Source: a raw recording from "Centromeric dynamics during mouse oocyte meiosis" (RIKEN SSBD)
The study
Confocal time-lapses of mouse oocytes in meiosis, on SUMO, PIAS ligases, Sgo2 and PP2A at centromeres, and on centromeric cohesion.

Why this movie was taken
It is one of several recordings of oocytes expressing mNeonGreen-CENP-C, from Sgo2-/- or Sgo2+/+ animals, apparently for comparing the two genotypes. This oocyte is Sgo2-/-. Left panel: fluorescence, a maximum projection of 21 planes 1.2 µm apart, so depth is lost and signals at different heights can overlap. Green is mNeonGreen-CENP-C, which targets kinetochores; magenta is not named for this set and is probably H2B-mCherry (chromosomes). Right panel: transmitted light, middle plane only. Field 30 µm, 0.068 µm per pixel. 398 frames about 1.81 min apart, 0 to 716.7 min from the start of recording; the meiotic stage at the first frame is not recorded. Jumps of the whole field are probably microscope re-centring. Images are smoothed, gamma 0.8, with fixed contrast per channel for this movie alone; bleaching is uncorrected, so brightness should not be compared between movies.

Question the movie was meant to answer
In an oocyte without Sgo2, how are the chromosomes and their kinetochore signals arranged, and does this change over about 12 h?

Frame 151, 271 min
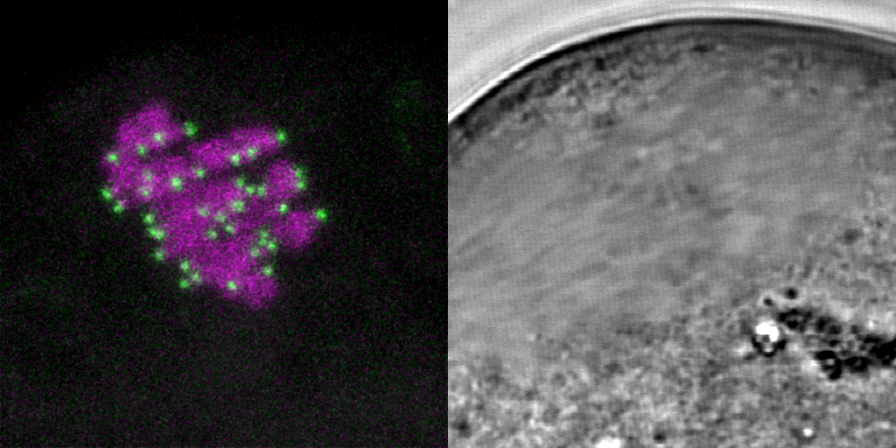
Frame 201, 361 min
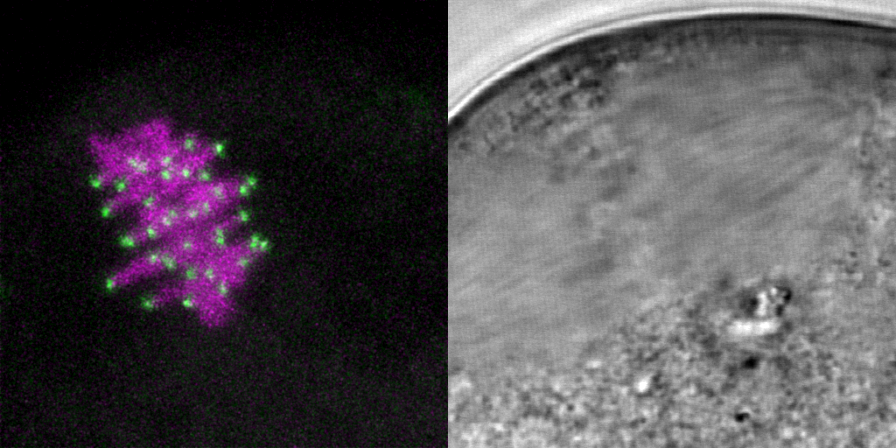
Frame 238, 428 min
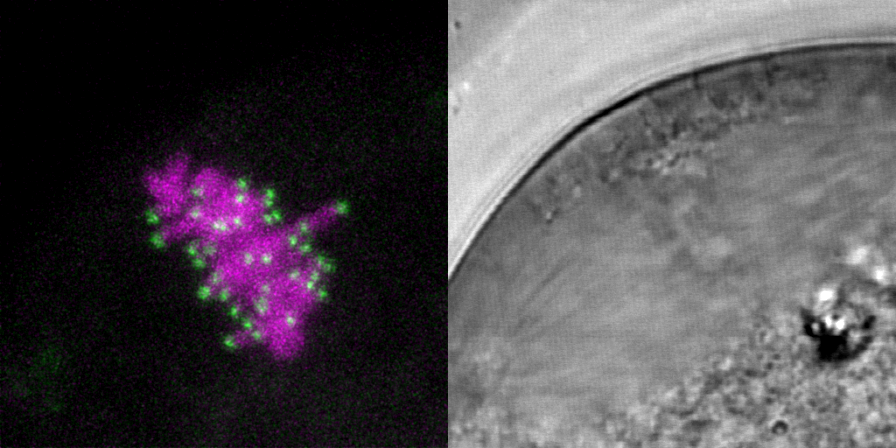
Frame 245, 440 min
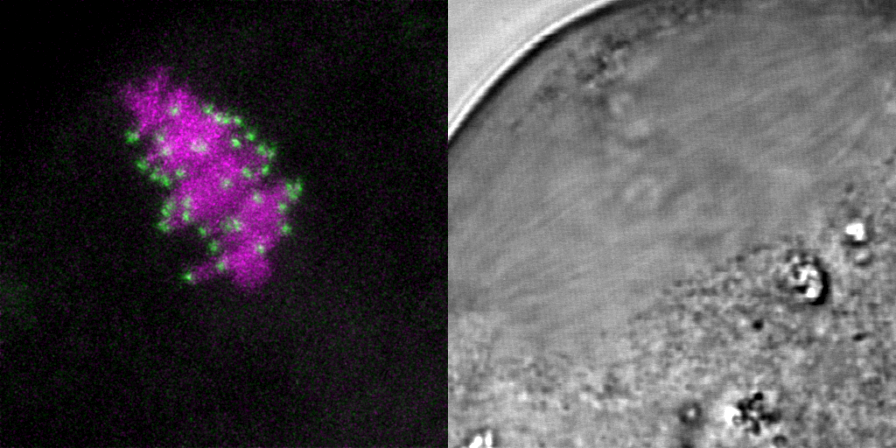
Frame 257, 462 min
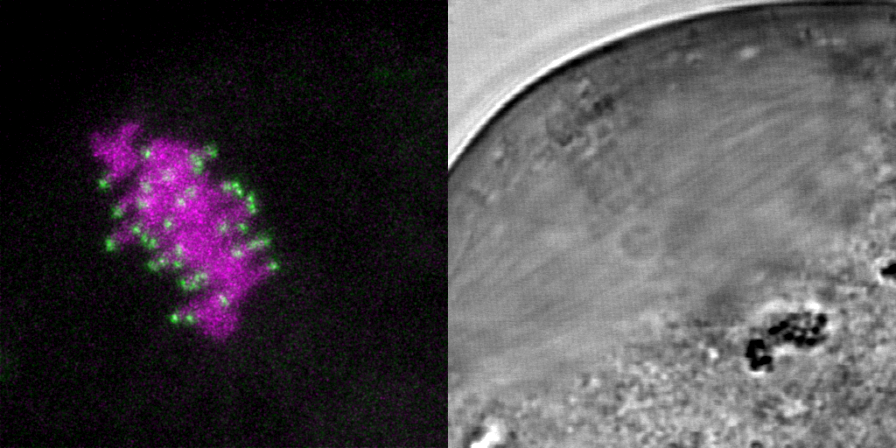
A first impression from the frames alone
Bivalents change shape together, from bulky lobes to thin CENP-C-tipped arms around a dense equatorial core. Frames: at 327-347 min the mass has bulky, rounded chromatin lobes near its pole-facing edges. By 361-388 min both edges carry thin tapered arms with a CENP-C focus at the tip, and most chromatin lies in a central core. The thin-arm form largely persists to 717 min. The notes call this congression, but the shape of many chromosomes changes within about an hour after more than 5 h near the equator, which suggests a whole-cell switch. Established knowledge: in mouse oocytes stable kinetochore fibres form late in meiosis I as CDK1 activity rises. Inference: this may be the time when end-on attachments stabilise throughout the spindle, or when pericentromeric chromatin becomes easier to stretch without Sgo2. Reorientation relative to the projection could contribute.

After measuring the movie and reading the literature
Chromosome plate seen edge-on and tightening, no switch
In one mouse egg cell lacking Sgo2, chromosomes that seemed to change shape together within an hour in fact changed over about two hours, in a way that a turning and tightening chromosome plate can explain, although flat projections cannot say how much each contributes.

First, what could not be tested. All frames are maximum projections, so plate tilt and single-bivalent shape are unmeasured here, and no attachment marker is present. Projection can itself produce much of this picture. N is one oocyte and one main episode.

The first reader saw the chromosomes of an Sgo2-null oocyte change together at 327-388 min from bulky lobes to thin CENP-C-tipped arms around a dense core. The picture does change: area falls from 135 to 90 µm² and axial chromatin spread from 3.0 to 1.7 µm, while the long axis stays at 15-16 µm. Four of five fitted measures take 104-153 min; only the tip ratio gives a sharp step (10 min), and most of that step goes when the plate's own axis is used.

A compact plate with two kinetochore rows was already present at 124-137 min, was lost from view, returned, and partly broadened at the end. When early and late frames are matched for an edge-on view, the tip ratio is the same, 0.54 and 0.54. In 2 of 5 other movies, both Sgo2-/-, the plate visibly turns and lobes become thin-tipped arms or the reverse within 40-50 min. Two Sgo2+/+ oocytes also alternate broad and compact views. Tip ratio falls with aspect in 6 of 6 movies, but clearly in only 4.

Several results go against a pure change of view. At matched aspect the late plate is smaller (109 to 92 µm²) with a denser core (0.48 to 0.61). At aspect 1.4-1.7 the late tip ratio is lower (0.60 to 0.53), and matched edge-on row separation is larger late (4.36 to 5.07 µm). The 124-137 min frames alone have a tip ratio of 0.63, and a small drop remains near 342-358 min. The row difference is absent on the transmitted-light axis and across the episode itself, so slow lengthening is neither shown nor excluded. In simulation a tilted, elongated plate and an untilted, scattered plate fit equally well, and spindle fibres stay in focus.

The best reading is therefore a mixture of changing view and ordinary plate tightening, in unknown proportion. A synchronous whole-cell switch is not supported, and an Sgo2-specific cause is not shown. The record has no paper text and the source paper was not found. The nearest opened paper, PMC3816256, already reports delayed congression and bi-orientation, fewer end-on attachments and more stretching without Sgo2, and describes normal plate formation. Nothing new is established here.

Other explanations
1. Real congression or plate tightening as the larger part. For: untilted-scatter model fits equally; in-plane fibres; matched-view compaction. Against: a compact plate had already formed by 124-137 min. About 33%.
2. Synchronous whole-cell switch to stable end-on attachment. For: tip-ratio fit of 10 min width at 349 min; drop 0.60 to 0.53 near 342-358 min; lower late tip ratio at aspect 1.4-1.7. Against: four geometric measures take 104-153 min; no rise in row separation across the episode; same tip ratio at matched edge-on views. No attachment marker, so untested directly. About 8%.
3. Bivalent lengthening or softer pericentromeric chromatin through loss of Sgo2. For: edge-on row separation 4.36 early and 5.07 µm late; PMC3816256 reports overstretching. Against: no difference on the transmitted-light axis; two Sgo2+/+ oocytes show thin tips and falling tip ratios too, 0.72 to 0.58 (L5) and 0.80 to 0.66 (L3). Genotypes were not compared statistically. About 5% as the cause of this episode; slow lengthening alongside it stays possible.
4. Bleaching, gain or saturation. Against: within-frame ratios, few saturated pixels, constant focus count. About 4%.

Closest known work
PMC3816256 (opened, selected passages; Rattani et al., Sgol2 in mouse oocytes). Same: live Sgo2-null oocytes with H2B-mCherry and a kinetochore marker; delayed congression and bi-orientation, fewer end-on attachments, more stretched bivalents; it also summarises the ordinary sequence from prometaphase belt to metaphase plate. Differs: stretching is described as present from early on and more pronounced once bipolar spindles form; the passages read describe no synchronous late switch. Left as new here: nothing established.
PMC8629431 (opened, selected passages): centromeric cohesin and co-orientation in mouse oocytes; nothing on this event in the passages read.
PMC6063951 (not opened; abstract): single bivalents rotate in prometaphase I; not the plate.
PMC7363986 (not opened; abstract): stretching without spatial separation from Aurora B/C.

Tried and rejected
Pairing homologues by frame-to-frame tracking failed: 57% of foci linked against 34% for a point-reflected control, with similar median displacement, so no per-bivalent lengths exist. Pair-distance correlation was noisy (peak 2.6-6.6 µm) and arm width showed no trend (medians 2.5-5.7 µm); both unused, so "thin arms" is supported by eye and by the tip ratio, not by a width measurement. The 10-min fit was not taken as a switch because most of the step goes on the plate's own axis. Transmitted-light axis in the other movies jumped, so minor-axis measures were used. 160922 L1 after about 425 min and Sgo2+/+ L3 after about 243 min were left out of the correlations (blur, anaphase, black frames). The correlation blocks (6-19 per movie) are autocorrelated, so no p values are given. My first version said no stretch was detected and put more weight on tilt; a check made me narrow both.

